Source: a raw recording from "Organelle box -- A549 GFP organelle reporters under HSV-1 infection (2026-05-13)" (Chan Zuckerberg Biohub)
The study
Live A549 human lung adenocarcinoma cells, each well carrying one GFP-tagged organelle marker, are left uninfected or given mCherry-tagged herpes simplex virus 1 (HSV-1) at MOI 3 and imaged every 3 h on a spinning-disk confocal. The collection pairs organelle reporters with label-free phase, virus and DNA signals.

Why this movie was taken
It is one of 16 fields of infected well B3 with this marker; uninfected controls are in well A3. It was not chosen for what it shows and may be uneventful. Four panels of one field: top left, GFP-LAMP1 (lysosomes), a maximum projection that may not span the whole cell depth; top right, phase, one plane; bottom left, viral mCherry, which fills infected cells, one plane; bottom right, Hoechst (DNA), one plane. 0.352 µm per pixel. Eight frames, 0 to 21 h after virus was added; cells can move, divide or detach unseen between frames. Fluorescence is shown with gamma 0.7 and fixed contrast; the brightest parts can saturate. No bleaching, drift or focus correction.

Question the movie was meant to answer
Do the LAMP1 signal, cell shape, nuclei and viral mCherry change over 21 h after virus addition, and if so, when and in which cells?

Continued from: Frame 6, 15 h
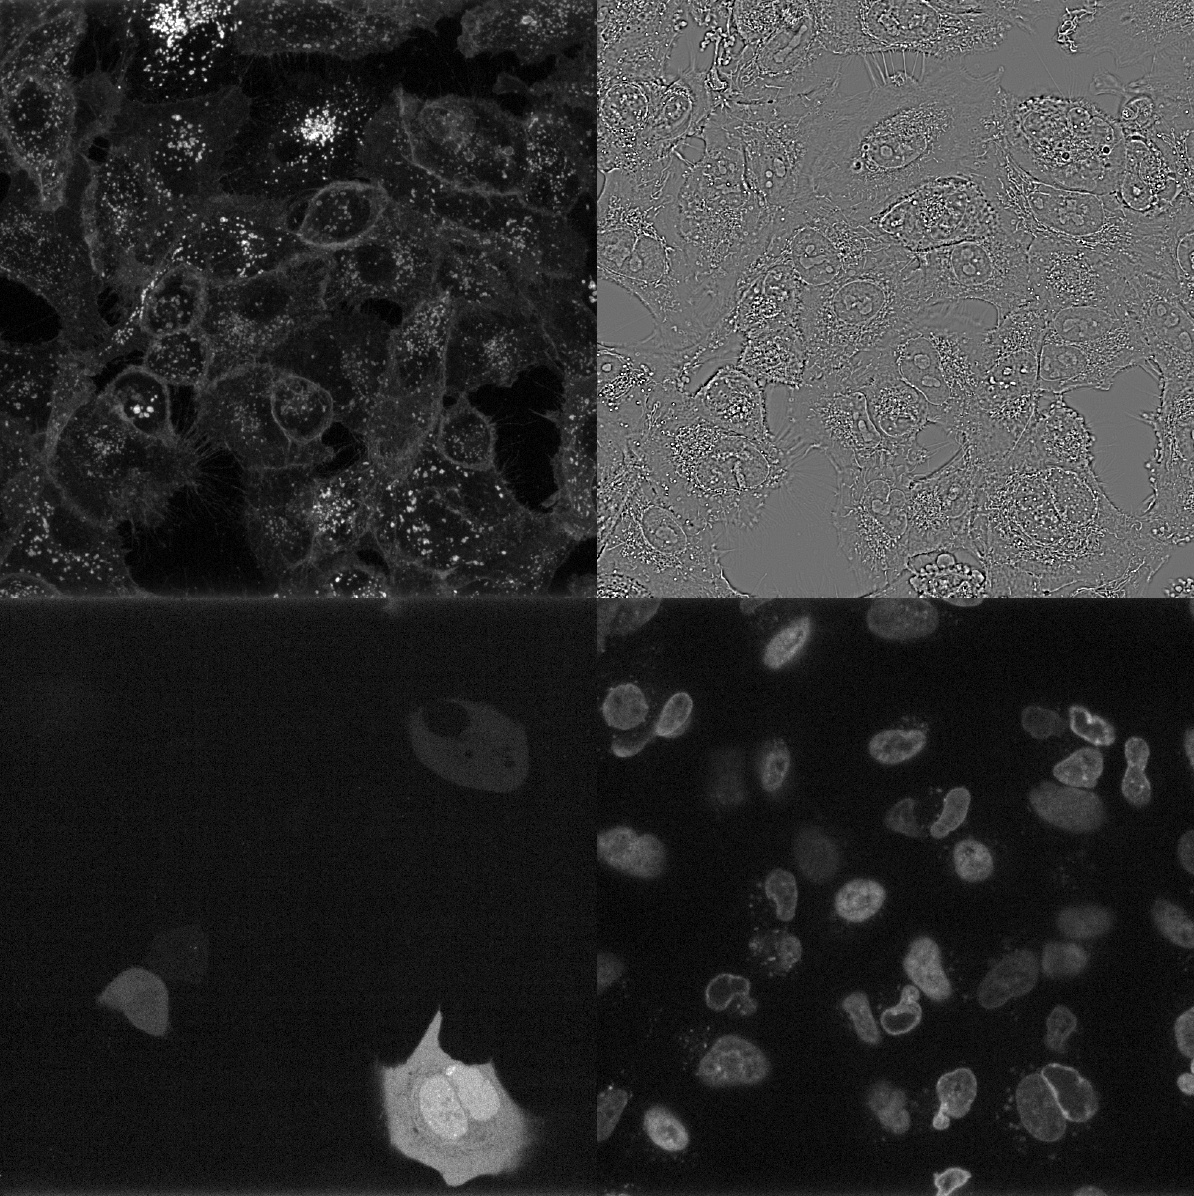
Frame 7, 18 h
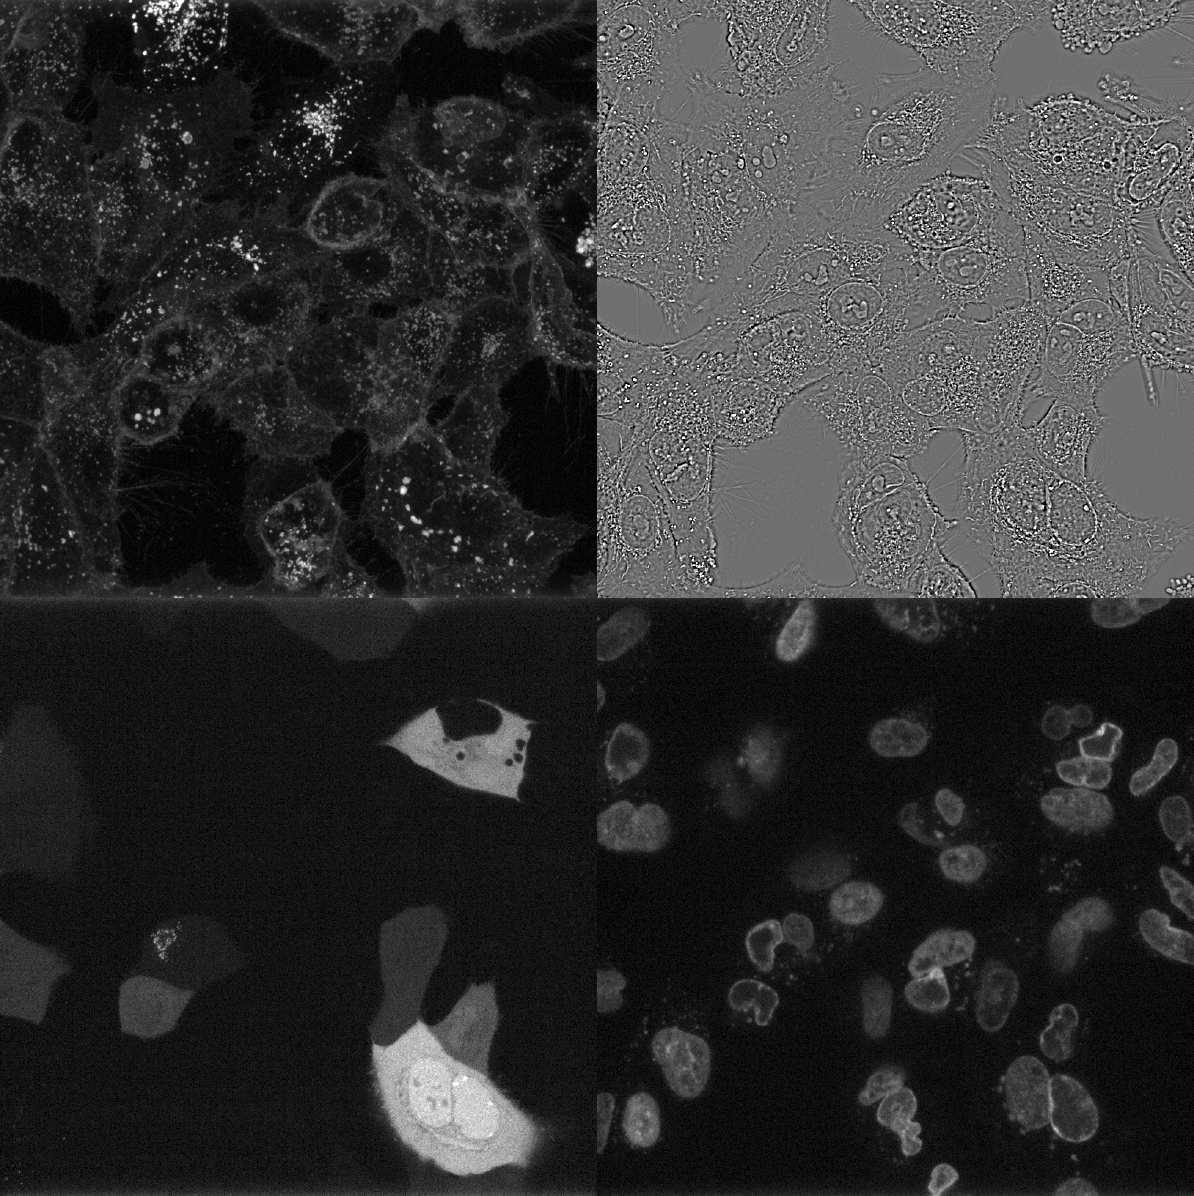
Infection now reaches many more cells, and viral protein output is surging in one late starter. The upper-right positive has brightened about eightfold while its rounded outline pulled in between pointed attachments, as the binucleate cell did earlier, and the nuclei within it are now sharply rimmed. Its mCherry-free hole contains a dim nucleus, so a separate, perhaps engulfed, cell is more likely there than a vacuole.

Two neighbours touching the binucleate cell are newly positive, which fits local spread, but others at the top and left edge could be slower primary infections. The large one at the left is evenly filled and holds a hollow nucleus beside a textured one that at 15 h lay in a separate, mCherry-negative cell, so two cells may have fused. The first positive cell's neighbour is now convincingly infected: its nucleus has hollowed, and mCherry foci overlie it, probably viral assembly or replication sites.

The rim-nucleated cell has lost its LAMP1 ring, and its nucleus now abuts a neighbour's, still without mCherry. At the lower centre, a lysosome-packed cell with a lobed nucleus has rounded inside a LAMP1 ring against a wider cell, the start of a probable cell-in-cell arrangement. In the binucleate cell, dispersed LAMP1 puncta have given way to fewer, larger bodies, suggesting late lysosome clustering or fusion. Gaps keep widening as mCherry-negative cells also retract; the lysosome-rich cell remains mCherry-negative.

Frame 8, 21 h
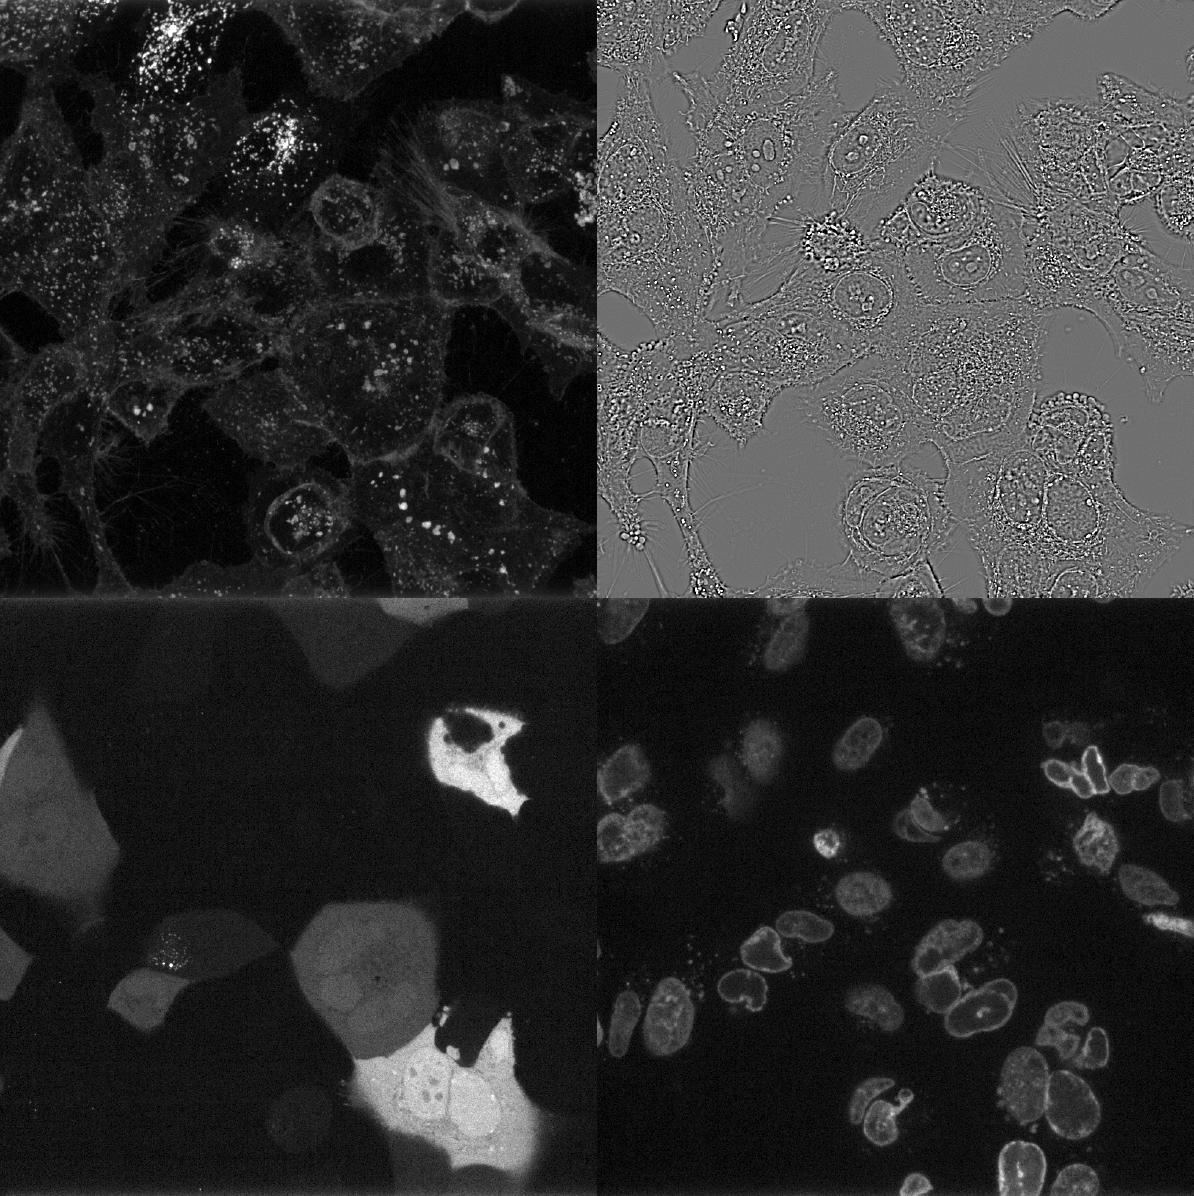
Infected cells now appear to be joining into shared cytoplasm. The dim positive neighbour above the binucleate cell and the mCherry-negative cell beside it, which held the rimmed nucleus, have become one polygon with at least three nuclei, even mCherry and no visible internal boundary. HSV-1 gB, gD and gH/gL can fuse cells [PMC10144430]; independent expression in the second cell is less likely. The polygon is about twice as bright as its positive half was, so synthesis continued as well as mixing. A sharp mCherry step shows it has not mixed with the binucleate cell, whose other neighbour now matches its brightness and may have fused with it.

Viral output also rises in cells at the left and top, including a second lysosome-rich cell at the top edge that is now faintly positive, so packed lysosomes don't prevent infection. The upper-right positive keeps brightening and contracting. At the lower centre, a round, faintly positive cell with a lobed nucleus lies within a LAMP1 ring inside a wider, mCherry-negative cell whose nucleus is bent into a crescent. That is the form of an entotic cell-in-cell pair [PMC10787830], so this ring is probably a vacuole or the inner cell's surface rather than a retracting edge.

The polygon cell now carries enlarged LAMP1 bodies, as the binucleate cell still does, consistent with late lysosome clustering or fusion. An mCherry-negative cell has collapsed around a small, condensed nucleus, probably dying, though infection as the cause is unproven.

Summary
HSV-1 delivers its DNA to the nucleus, builds replication compartments there and diverts the cell to making viral protein. GFP-LAMP1 reports lysosomes and probably some surface membrane. From 0 to 6 h the A549 sheet stayed mCherry-negative and closed its gap, so motility and adhesion still worked. At 9 h one contracting cell became faintly mCherry-positive, its chromatin pressed to the nuclear rim, and a left-edge cell was probably starting too. By 12 h the first cell had brightened about eightfold, then levelled off, and a binucleate cell was expressing while still spread; its mCherry surged by 15 h, when one nucleus had a chromatin rim. From 15 to 21 h more cells turned positive, the upper-right cell brightened and later contracted, gaps spread and diffuse LAMP1 kept falling. Lysosomes clustered early in the first infected cell, but the binucleate cell kept dispersed puncta until fewer, larger LAMP1 bodies replaced them by 18 h. Cells probably fused at the left by 18 h and in a multinucleate polygon at 21 h. The central lysosome-rich cell stayed mCherry-negative; a second one, at the top, turned faintly positive by 21 h.

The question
Largely answered for the well. Viral mCherry is absent through 6 h, first seen at 9 h, and covers about a third of the field by 21 h; uninfected fields stay at background. Emptied, rimmed nuclei accompany it in several cells from 9 h, although some lack mCherry; uninfected nuclei can be lobed and rimmed but not emptied. Three infected fields all tightened until about 6 h and then reopened, ending with gaps over 23 to 35% of the area, against 3 to 5% in three uninfected fields, so retraction goes with infection even where mCherry is not seen. Diffuse LAMP1 within cells roughly halved in infected fields but fell only about 15 to 27%, mostly by 6 to 9 h, in uninfected ones. LAMP1 puncta dimmed even more in uninfected wells, so that loss cannot be credited to virus. Perinuclear clustering in the first positive cell and enlarged bodies in the binucleate cell are single-cell observations, and clustering also occurs without infection. Fields share one well per condition and started at different densities, and nothing here separates lost reporter from bleaching or thinner cells.

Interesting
1. One tight LAMP1 ring is probably a cell-in-cell structure. Two cells side by side at 15 h are nested by 21 h, the round inner one faintly mCherry-positive, the outer nucleus a crescent. Entotic vacuoles recruit LAMP1 and bend the host nucleus in other work [PMC10787830]. A mid-field ring and the upper-right cell's nucleus-containing hole may be similar. Moderate to good confidence; test with z-stacks, membrane dye and ROCK inhibition, comparing uninfected wells.

2. The earliest positive cell never became bright, whereas the later binucleate and upper-right cells surged to about five times its level. Early onset and margination may not predict protein output; HSV-1 output varies widely between cells in other work [PMC6570482], and cell size, genome dose or stalled infection could explain this. The difference is clear, its cause unknown. Test by tracking many cells with a late-gene reporter and single-cell virus yield.

3. The polygon may be a syncytium whose lysosomes enlarge as cytoplasm merges, although the binucleate cell's bodies enlarged too. Multinucleate cells also occur uninfected, but here the joining itself falls between two frames. Fusion is fairly likely, its lysosomal link speculative. Test by mixing differently labelled cells, using glycoprotein B-deficient virus, and imaging lysosomal pH and cargo at shorter intervals.

